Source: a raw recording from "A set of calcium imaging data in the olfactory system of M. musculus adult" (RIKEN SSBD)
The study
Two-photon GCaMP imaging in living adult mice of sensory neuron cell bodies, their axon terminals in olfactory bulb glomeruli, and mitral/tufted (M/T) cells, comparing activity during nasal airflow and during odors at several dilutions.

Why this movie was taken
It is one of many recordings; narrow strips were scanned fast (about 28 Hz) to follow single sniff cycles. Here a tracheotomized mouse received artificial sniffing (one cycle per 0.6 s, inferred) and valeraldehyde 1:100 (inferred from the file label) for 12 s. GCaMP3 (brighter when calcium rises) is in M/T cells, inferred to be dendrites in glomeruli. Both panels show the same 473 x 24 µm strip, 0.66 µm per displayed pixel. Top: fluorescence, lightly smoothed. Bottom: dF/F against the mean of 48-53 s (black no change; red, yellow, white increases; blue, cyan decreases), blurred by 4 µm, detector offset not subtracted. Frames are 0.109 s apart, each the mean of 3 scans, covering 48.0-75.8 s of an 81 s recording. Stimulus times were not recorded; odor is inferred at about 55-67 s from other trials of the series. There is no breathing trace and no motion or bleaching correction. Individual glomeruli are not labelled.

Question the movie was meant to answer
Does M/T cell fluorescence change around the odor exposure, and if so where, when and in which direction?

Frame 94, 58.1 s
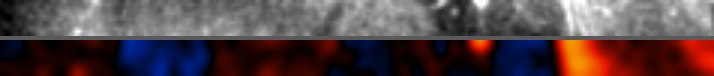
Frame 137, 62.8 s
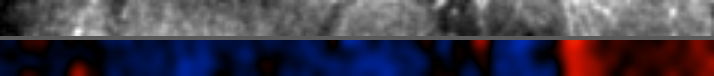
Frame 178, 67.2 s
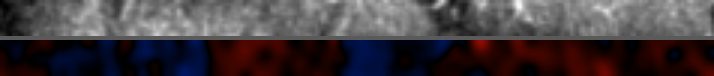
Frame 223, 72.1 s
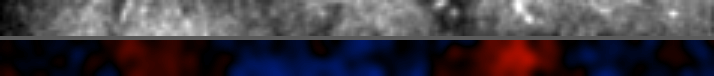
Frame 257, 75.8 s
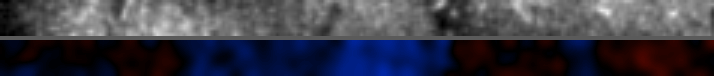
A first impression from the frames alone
Two suppressed territories enter and leave suppression on different schedules, and both overshoot after odor. The strip is below baseline by 55.1 s, with the first odor-driven rise of its neighbour. The notes measured a slower decline in the 60 µm patch, over about 2.5 s. At the end the strip is already slightly above baseline at 67.2 s, while the patch is still partly low and is clearly raised only by 67.8-68.6 s. The rebounds differ too: the patch's is nearly gone by about 71 s, while the strip's is still strong at 72.1 s and weak at 75.8 s. A single bulb-wide inhibitory signal, bleaching or uniform depth drift should not give two onset speeds and two rebound durations. I infer at least two forms of suppression: perhaps fast local inhibition or immediate loss of sensory input in the strip, and slower recruitment or receptor-level antagonism in the patch. The mechanism is not visible here.

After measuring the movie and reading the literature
Two odor-dimmed patches stay bright for different times
In one mouse's smell center, two small areas that dim during an odor both brighten above normal when it ends, and in all four recordings of that same spot one stays bright longer; whether they also dim at different speeds varied between recordings, and the cause was not tested.

Tests that would settle the cause could not be run: there are no blank trials, other doses, sensory-terminal imaging, drug block or calcium-insensitive label. What follows is one patch and one strip in one field of one mouse, over four trials, with columns chosen by eye.

Both areas dim while valeraldehyde excites their neighbors, and both brighten above baseline when it ends, in 4 of 4 trials. In clean air both follow the 0.6 s artificial sniff. During odor this rhythm shrinks to about a quarter to a half, while an area between them keeps most of its rhythm, so airflow continues. Troughs sink too, so suppression is more than missing peaks.

Rebound is the firm part. From 71.5 s the strip is 5.5-6.9% above baseline and the patch -0.7 to 3.9%, longer in the strip in 4 of 4 (paired p = 0.008). It holds in the gray panel and in dim as well as bright pixels. Trial 17 is weakest: with one baseline its interval just includes zero. The strip's sniff-locked responses are also larger after odor in 4 of 4, within error in trial 19; the patch's are unchanged. The clip ends before the strip returns.

Onset is less secure. The patch is clearly slower in 2 of 4 trials, uncertain in one and not slower in one (p = 0.10). Its right side is slower in 4 of 4, and a fast step plus neighboring excitation fits as well as a slow decline in two trials. I first read this as overlap with excitation. A further test went against simple spill: the best-fitting neighbor lies to the left, but its coefficient is larger on the patch's right, and the trial with the strongest neighbor excitation shows no lag. The cause of the slow onset is therefore open.

At offset the strip leads by 0.1-0.3 s in 3 of 4 by one measure, less than a sniff, and the order in trial 17 depends on the measure.

Averaging three scans and whole sniffs cannot make a difference of seconds, but does make the offset gap unsafe. In-plane movement is at most 0.4 µm; axial drift and blood flow are not excluded.

Different time courses do not show two mechanisms: one suppression with area-specific gain would suffice. The nearest opened paper, PMC8059884, links suppressed M/T calcium often to reduced glutamate. A comparison of rebound duration between suppressed areas is what I did not find in passages read, but the likely source paper was unavailable and may plot it.

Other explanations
1. Two distinct suppression mechanisms: about 20%. For: time constants separate in 2 of 4; late rebound differs in 4 of 4. Against: no onset difference in 16, uncertain in 17; onset graded within the patch; offset difference sub-sniff. Not tested by block or sensory-terminal imaging.

2. One mechanism with area-specific strength, adaptation and post-odor gain: included in the main explanation. Patch overshoot fell over trials (14.2, 13.9, 9.4, 6.3%) and its onset slowed while band excitation fell. Four trials cannot separate trial order from drive.

3. Motion, depth drift or bleaching: about 7% as the main cause. Shift at most 0.4 µm in plane; after odor the left, middle and band areas are below baseline while the strip is above. Axial drift is unmeasured and could contribute.

4. Blood-flow absorption: about 5%. Timing and borders argue against it; no label tests it.

5. Baseline choice or pre-odor drift: limits onset fits in 16 and 17, where both areas dipped before odor. It does not remove the late rebound, except that trial 17 becomes marginal with the 51-54.9 s baseline.

6. Processing: three-scan averaging (0.109 s) and whole-sniff averaging cannot create differences of 1 s or seconds, but make the 0.1-0.3 s offset gap unsafe. The 4 µm blur mixes only borders. Unsubtracted detector offset and display smoothing change amplitude, not sign or order; the gray panel agrees in 4 of 4. Columns were chosen by eye. The clip ends at 75.8 s, so the strip's return to baseline is not seen.

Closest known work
NEAREST: PMC8059884 (opened): glutamate and calcium imaging in M/T glomeruli. Same: diverse slow dynamics and suppressive M/T responses (1.8% of glomerulus-odor pairs in anesthetized mice, 21% in awake), usually without glutamate excitation and often with reduced glutamate. Left as new: two suppressed areas in one field with different rebound durations, repeated in 4 of 4 trials. I did not see that comparison in the passages read.

PMC6597857 (opened): artificial inhalation, GCaMP6f; inhalation-linked suppression rare (9% of MC, 2% of sTC pairs). Differs: no post-odor rebound in passages read.

PMC11908152 (opened): M/T glomeruli in awake mice; suppression grows with excitation. Differs: dose, not kinetics.

PMC13116878 (opened): basal glomerular activity partly airflow-driven; mentions glomeruli with graded decreases to odor. Differs: no onset or rebound timing in passages read.

PMC7335155 (opened): mixture antagonism in OSNs; receptor antagonism as a candidate only.

PMC3610170 (opened): offset responses can follow sniff bursts in awake mice; unlikely here because the 0.6 s rhythm is steady.

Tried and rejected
- In-plane motion as cause: at most 0.4 µm.
- Pumping stops during odor: rejected, the middle area stays sniff-locked.
- Suppression as only clipped sniff peaks: rejected, troughs also fall.
- Neighbor spill as the settled cause of slow onset: downgraded from my first draft, because the coefficient grows away from the best-fitting neighbor.
- Earlier strip recovery as a repeatable effect: not upheld.
- Rebound as a product of one baseline choice or of the color panel: rejected, though trial 17 is marginal with one baseline.
- Rebound confined to one bright neurite: rejected, dim pixels 6.0-7.6%, bright 7.1-9.0%.
- A last literature search on OSN inhibition could not run; search limit reached.

